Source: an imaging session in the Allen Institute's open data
# A visual cortex neuron receives excitation when there is nothing to see

On the thickest dendrite of one neuron in mouse primary visual cortex, 40 to 50 µm from the cell body, two spots receive the most glutamate when the mouse runs in front of an empty grey screen. A grating of any direction shuts them down within about a tenth of a second. They lie 7 µm apart and release together more often than chance, as if one axon supplied both. Further along the same dendrite, other inputs do what is expected of visual cortex and answer to stripes of one orientation.

Other inputs to this cell mark the moment a pattern ends, or prefer a pattern that stands still. This variety matters when the visual world suddenly stops following the animal's movements. Each kind of disruption reaches the dendrites largely through inputs that already prefer the resulting image. Two inputs, however, answer to every disruption, and one of them is hard to explain by its visual preferences. All of this comes from one neuron, in one mouse, over 72 minutes.

## The cell and the experiment

A cortical neuron collects thousands of excitatory synapses, from its neighbours, from the thalamus and from other cortical areas. Its spikes reveal only the outcome of combining them. Here the neuron carried the fluorescent sensor iGluSnFR4f, which reports glutamate arriving at individual synapses (Aggarwal et al., 2025, Nature Methods). The signals therefore describe what other cells tell this neuron. A second, red sensor reported calcium.

Two fields of dendrite were imaged together, one of them including the cell body. The cell looks pyramidal, but its type and layer were not recorded. The fields held 65 active release sites, each a small spot that may contain more than one synapse. Signal sizes are fractional changes in fluorescence (ΔF/F), where 1 means a doubling. The signal has a positive floor, so differences between conditions mean more than absolute levels.

The mouse, a 16-week-old male, was head-fixed on a wheel and ran for 47% of the session. In a passive test it saw gratings drifting in 14 directions for about a third of a second each, separated by grey, with occasional still or omitted gratings. Then, for 26 minutes, the wheel drove the motion of a grating, whose orientation defines 0°. On 140 occasions this coupling broke for a third of a second: the grating halted, vanished, or turned by 45° or 90°. These events are called mismatches. The passive test was then repeated. Later displays included a replay of prerecorded grating motion that ignored the wheel, and small patches to map receptive fields.

Gratings raised glutamate on average at 43 sites and lowered it at seven, and 57 sites distinguished between directions. Clear responses reached half their size in a median of 80 ms. Receptive fields could be located for 23 sites, and typically lay 10° from their common centre.

## Three sites signal an empty screen, and running reliably amplifies two

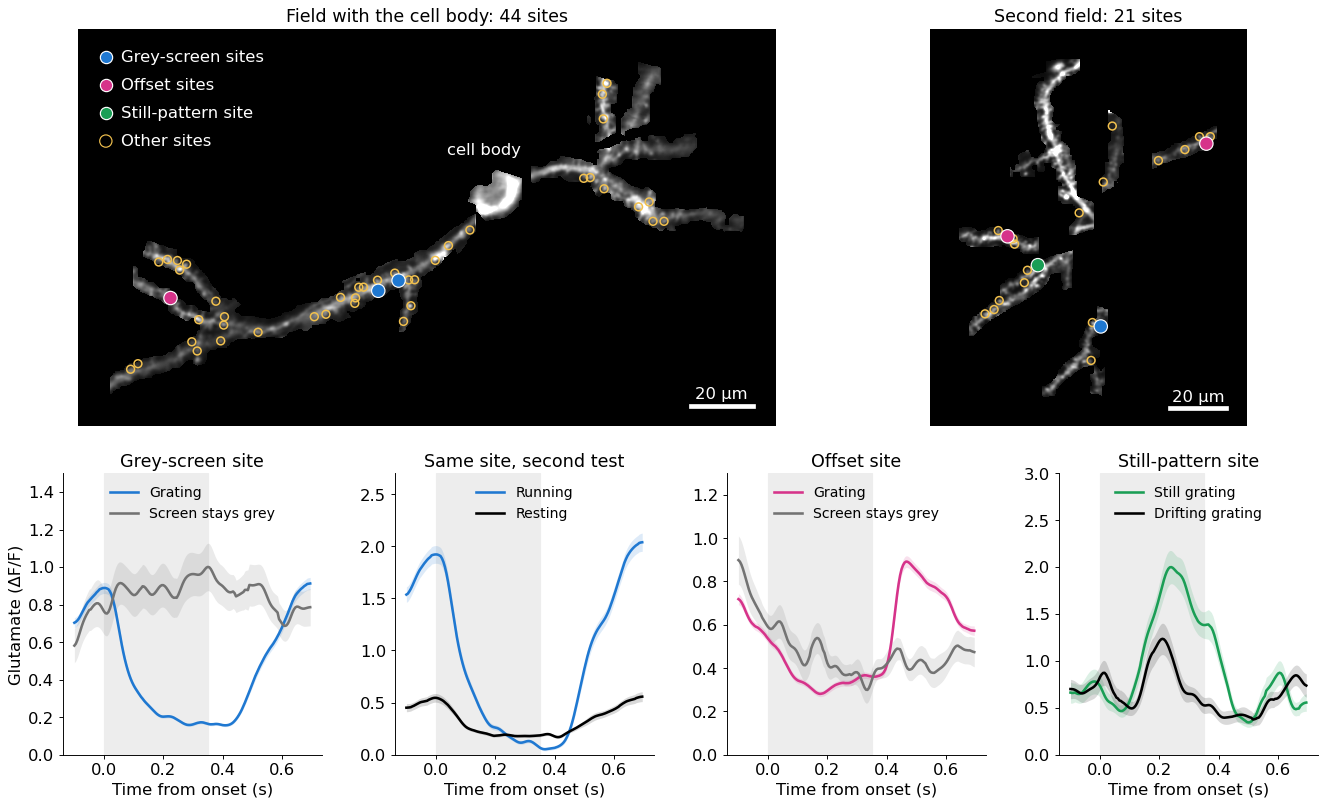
*Top: the imaged dendrites and their release sites. Bottom: average glutamate at example sites, with standard errors. Shading marks the time of the grating.*

Three of the 65 sites were strongly suppressed by gratings. At the pair on the thick dendrite, glutamate fell from 0.91 and 0.76 on grey to 0.24 and 0.25 during a grating. At a third site, in the second field, it fell from 0.94 to 0.52. Direction hardly mattered, and a still grating worked nearly as well as a moving one. These grey-screen sites therefore respond to the absence of pattern, whether or not anything moves.

They switched off faster than they switched on. Suppression was half complete in 75 to 80 ms, whereas recovery during long grey intervals took about 230 ms to reach halfway. Release then stayed high until the next grating. An omitted grating produced no burst at the expected time.

Running raised the pair's release on grey more than that of any other site. In the second passive test they went from 0.49 and 0.56 at rest to 1.82 and 1.20 during running. In the first test they went from 0.23 and 0.25 to 0.67 and 0.49, and they showed smaller increases in a later series of irregularly timed gratings. The third site increased clearly in the second test only. The typical site did not change on grey, although running enlarged grating responses at about three quarters of the 25 best-tuned sites.

Pattern overrode running. While the wheel-driven grating filled the screen, each grey-screen site had the same level during running as at rest, to within 0.01. Passive gratings likewise brought the pair down to about 0.2 whether or not the mouse ran. This argues against brain movement as the cause, since the brain moves whatever the screen shows.

Neurons that are suppressed by contrast have been known since the 1960s and usually make up 1 to 5% of those sampled. In mouse visual cortex, many are inhibitory VIP interneurons (Millman et al., 2020, eLife). This session shows the same kind of message arriving as glutamate. A plausible mechanism is a presynaptic cell that receives steady excitation during running, along with stronger inhibition from contrast of any orientation. Whether that cell lies in the thalamus or the cortex is unknown.

## Each mismatch mostly recruits inputs that prefer the new image

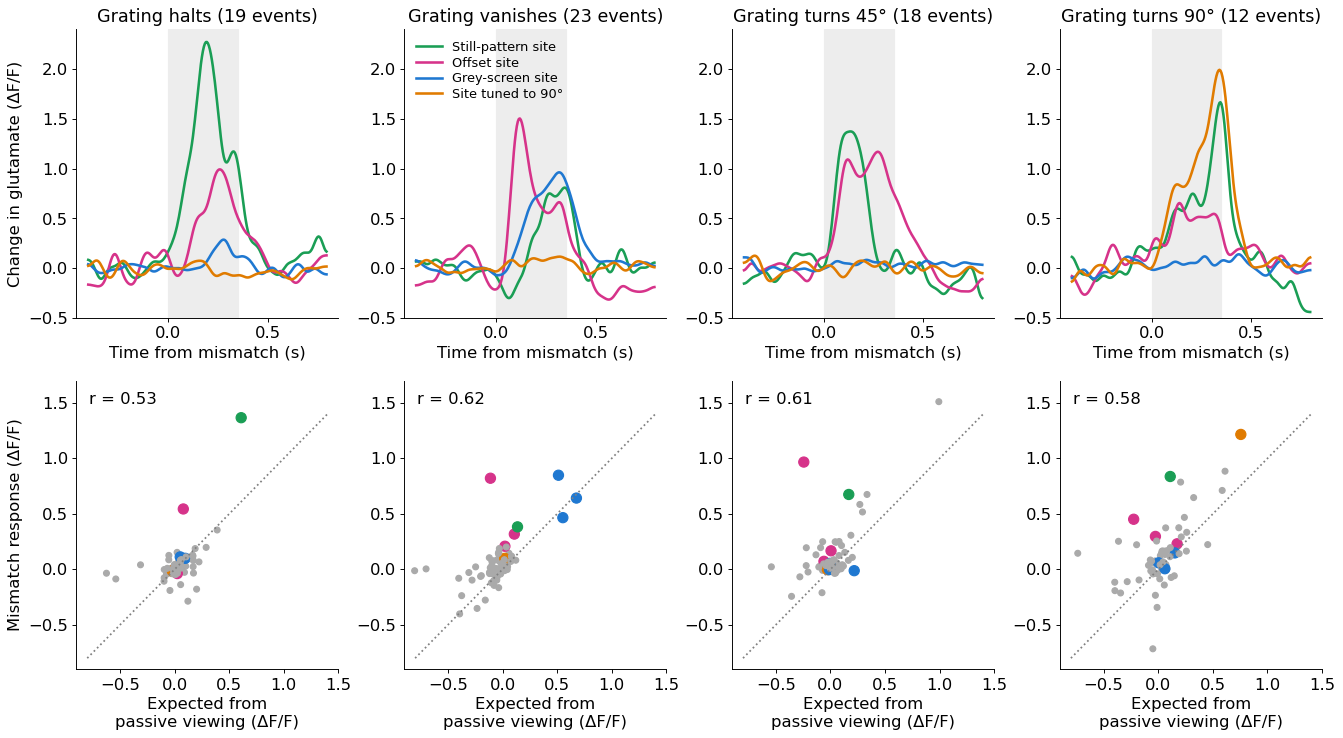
*Top: four sites during the four mismatches, while the mouse ran. Bottom: all 65 sites. The expected response is the passive response to the new image minus that to the drifting 0° grating. Dotted lines mark equality.*

Passive viewing revealed two more kinds of input. Three offset sites released a burst when a grating ended, one mainly in the second test. The burst peaked about 110 ms after the grating disappeared and then faded, unlike the sustained release of the grey-screen sites. One further site, here called the still-pattern site, had the strongest preference for a still 0° grating over a drifting one, 1.36 against 0.75.

Mismatches during running drew on these inputs selectively. A halt raised glutamate at only 4 of the 65 sites, led by the still-pattern site. A vanishing grating raised it at 18, including all three grey-screen sites and all three offset sites. Turns of 45° and 90° raised it at 16 and 29 sites. The halt, the classic violation of expected visual flow, thus recruited the fewest inputs. These counts are rough, since each rests on only 8 to 23 events.

Passive preferences predicted which sites would respond, with correlations of 0.53 to 0.62 across the four mismatches, or 0.2 to 0.4 without the three sites expected to respond most. Of all 14 passive directions, each turn's pattern best matched its own. Nor did turns need the mouse to be in control. Averaged over all sites and events, each turn added 0.10 during coupling. The same turns added 0.11 and 0.14 during replay, and the same gratings appearing from grey added 0.07 and 0.09.

One account of mismatch responses holds that cortex subtracts the image motion predicted from running from the motion it sees. Another holds that ordinary visual preferences, enhanced by running, suffice (Muzzu and Saleem, 2021, Cell Reports). Most of the large responses here fit the second account. However, passive preferences explained only about a third of the variation between sites during running, and less when the mouse was at rest.

## Two inputs answer to every mismatch

The still-pattern site and one offset site, both in the second field, responded to all four mismatches during running. Their responses to halts grew with running speed, with rank correlations of 0.65 and 0.45. An error signal should behave this way. But so should a detector of visual slowing, because a faster mouse loses more image speed when the grating stops.

The mouse supplied a test by stopping abruptly on its own 45 times, which also stopped the grating. The still-pattern site responded to these self-made stops with 0.70, compared with 1.87 for 11 imposed halts during fast running. Its response to turns also reversed with behaviour, from about +0.7 to +0.8 during running to about −0.7 at rest. Turned gratings always drifted at 2 cycles per second, whereas running typically produced 3.5. A turn therefore usually slowed the image for a running mouse and sped it up for a resting one. A preference for slow or still patterns could explain both signs, though perhaps not the full size of the halt response.

The offset site is harder to account for. It responded to imposed halts with 0.81 and not at all to self-made stops (−0.05). It responded to the 45° turn with 0.97, although a 45° grating suppressed it in passive viewing. It might simply have been marking the end of the 0° grating, yet passive switches away from that orientation produced no extra release. This site is the best candidate for an input that carries a prediction error. It could instead detect any abrupt end to fast motion, since the mouse's own stops took about a third of a second and imposed halts were instant.

The replay did not settle this. Only two of its halts fell during running. The six at rest drew just 0.2 to 0.3 from either site, but they interrupted slower motion. The offset site did answer four replayed 45° turns during running, with 1.1, so that response seems not to require control of the image.

## Fast running reduces many inputs, partly through image speed

When the wheel drove the grating, faster running did not bring more excitation. At 29 of the 65 sites, glutamate was lower when the grating moved at more than 3 cycles per second than at 0.4 to 2. Only a handful showed the reverse. The fields as a whole dimmed by just 1 to 3%, which argues against a loss of focus as the main cause.

Such a decline could be taken for the cancellation of self-generated motion. The replay points to a simpler contribution. With the mouse at rest and the grating moving on its own, fast motion lowered and raised much the same sites, with a correlation of 0.70 between the two patterns. Running speed during replay matched the pattern less well, at 0.34. Many presynaptic cells probably just prefer slower motion than a running mouse produces on this display.

The sizes did not match, though. The 29 sites fell by an average of 0.10 during coupling and by only 0.03 during replay at rest. The replay came later and contained less very fast motion, so the remaining difference cannot be assigned to prediction with any confidence.

## Some neighbouring sites behave like two contacts from one axon

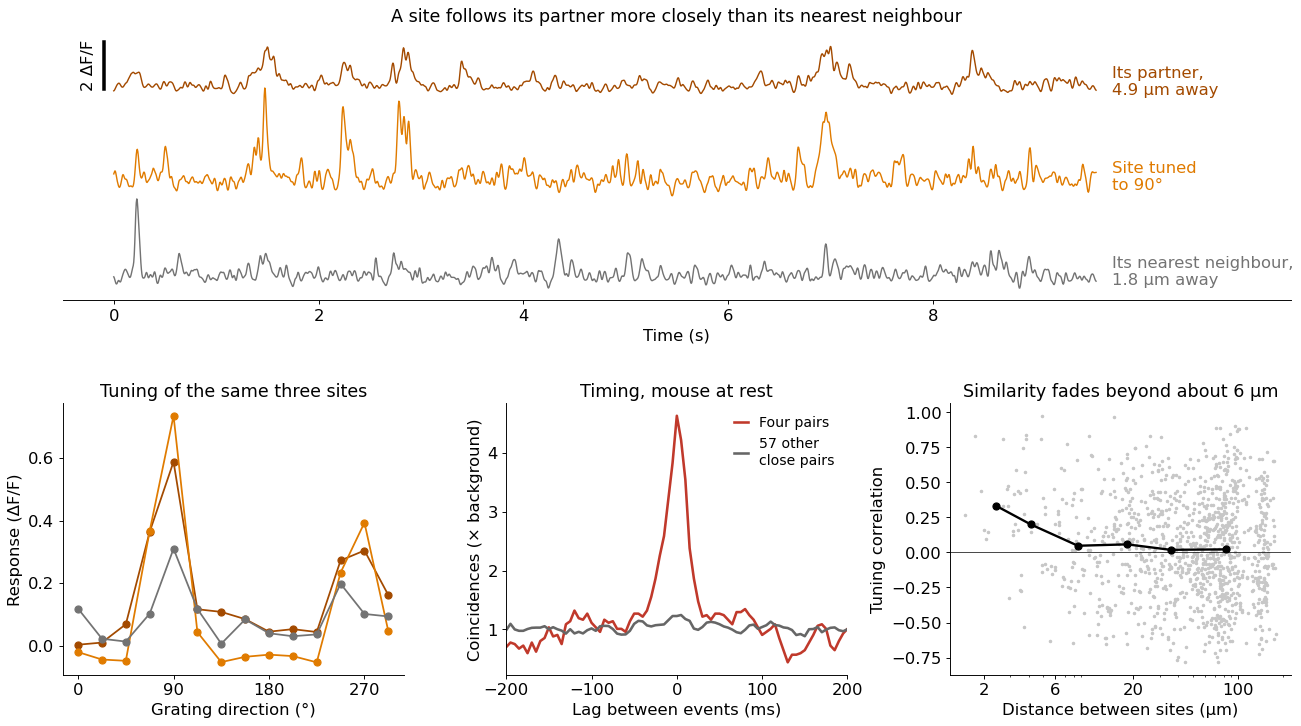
*Top and lower left: one synchronous pair and a closer neighbour. Lower middle: timing of release events in the four synchronous pairs and in all other pairs 3 to 8 µm apart. Lower right: tuning similarity of pairs within a field, with averages in black.*

Four of the five most synchronous pairs of sites, among 2,080 possible pairs, lay only 3.8 to 7.3 µm apart. With the mouse at rest, their release events fell within 20 ms of each other 2.1 to 4.9 times as often as at slightly longer delays. The other 57 pairs at similar distances reached only 1.15 times. Shared stimulus timing did not explain this: coincidences were 1.8 to 4.3 times as frequent within a trial as between repeats of the same grating.

One pair was the two grey-screen sites. Another shared a sharp preference for the 90° orientation, with tuning curves that correlated at 0.98. Spreading glutamate or scattered light should affect the closest sites most, and in these two cases it did not. One of the 90° sites fluctuated from trial to trial with its partner 4.9 µm away (correlation 0.48) far more than with a site 1.8 µm away (0.10). The grey-screen sites correlated at 0.37 with each other and at about 0.05 with neighbours half as far away.

The simplest explanation is one axon making two contacts. Electron microscopy of mouse visual cortex finds more than one synapse in about 11% of connections between layer 2/3 pyramidal cells, though typically tens of micrometres apart (Dorkenwald et al., 2022, eLife). Only 10 to 13% of detected events coincided in these pairs, as could happen if each contact releases unreliably and many events go undetected. No axon was traced, and two synchronized cells could look the same. Indeed, the fifth pair spanned the two fields and had unrelated tuning.

Beyond these pairs, order along the dendrite was weak and very local. Tuning curves correlated at an average of 0.23 for sites less than 6 µm apart, 0.05 at 6 to 12 µm, and 0.03 further away. The closest group still averaged 0.19 without the four pairs, but 14 of its 49 pairs were negatively correlated. Signal spreading between close sites may contribute to this residual similarity.

## A few sharply tuned inputs carry most of the direction signal

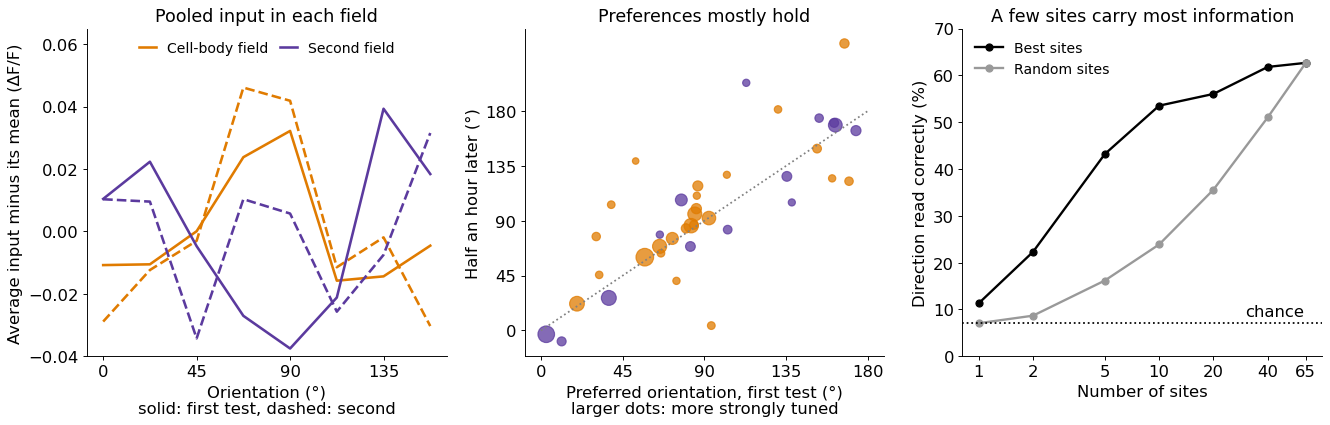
*Left: orientation tuning of the input averaged over each field. Middle: preferences of the 39 sites tuned in both passive tests; orientation repeats every 180°. Right: accuracy of reading one of 14 directions from a single trial not used for training.*

Tuning was widespread but unequal. Direction explained a median of 7% of a site's variation from trial to trial, and more than 25% at only 11 sites. All 65 sites together identified the direction of a single grating 63% of the time, where chance is 7%. The best five reached 43% and the best ten 54%, about as good as 40 sites chosen at random (51%). The weakly tuned sites may reflect unreliable release, or blends of several synapses with different preferences.

Around the cell body, the inputs leaned towards one orientation. Of 40 tuned sites there, 28 preferred orientations within 45° of 80°. Their field's pooled input preferred 74° in the first test and 79° in the second, and rose above its grey level 2.5 times as much for the best orientation as for the worst. The second field leaned weakly the other way, towards about 170°.

The sample is too small to conclude that different dendrites specialize. Randomly assigned preferences gave as strong a pooled bias as that near the cell body 6% of the time, and random division of the sites gave as large a difference between fields 12% of the time. Whether the neuron's firing follows the bias is also unknown. Calcium in the cell body showed only about 15 clear transients, in the first 16 minutes, too few to reveal a preference.

## Orientation preferences held while timing and strength shifted

Among the 39 sites tuned in both passive tests, preferred orientation shifted by a median of 14° over half an hour, compared with 42° between unrelated sites. The 11 most strongly tuned sites shifted by only 4°, despite 26 minutes of exposure to a single orientation.

Strength was less steady. The depth of tuning changed more than twofold at 14 of the 39 sites. A readout of direction that scored 60 to 79% within one test scored about 30% on the other. Timing changed too: responses moved by about 220 ms between tests, nearly half a cycle of the grating, but by 10 ms or less within each.

The likely cause is the position of the stripes. During coupling, 45 of the 65 sites rose and fell with the passing stripes, as thalamic cells and cortical simple cells do. A passive grating lasted less than one cycle, so such an input's response, and part of its apparent direction tuning, depends on where the stripes start. The turns began at random positions, and the two tests resembled turns starting nearly half a cycle apart. Position sensitivity during turns also predicted which strong responses grew or shrank between tests (correlation 0.60). The second test's stripes may have started where the wheel left them, or the mouse's gaze may have shifted. The image also dimmed by a third between tests. None of this is good evidence for synaptic plasticity.

## What this neuron has to work with

The inputs sampled here are a small and unusually active fraction of the cell's synapses, and inhibition was invisible. Even so, they supply a rich description of the screen: which orientation is present, where its stripes lie, whether it moves slowly, whether it has just ended, and whether there is any pattern at all while the animal runs. A neuron that summed them could respond to several kinds of mismatch without comparing a prediction with an image itself. That is a guess about this cell's output. What the session shows is that much of the selectivity for such events is already present in the glutamate it receives.

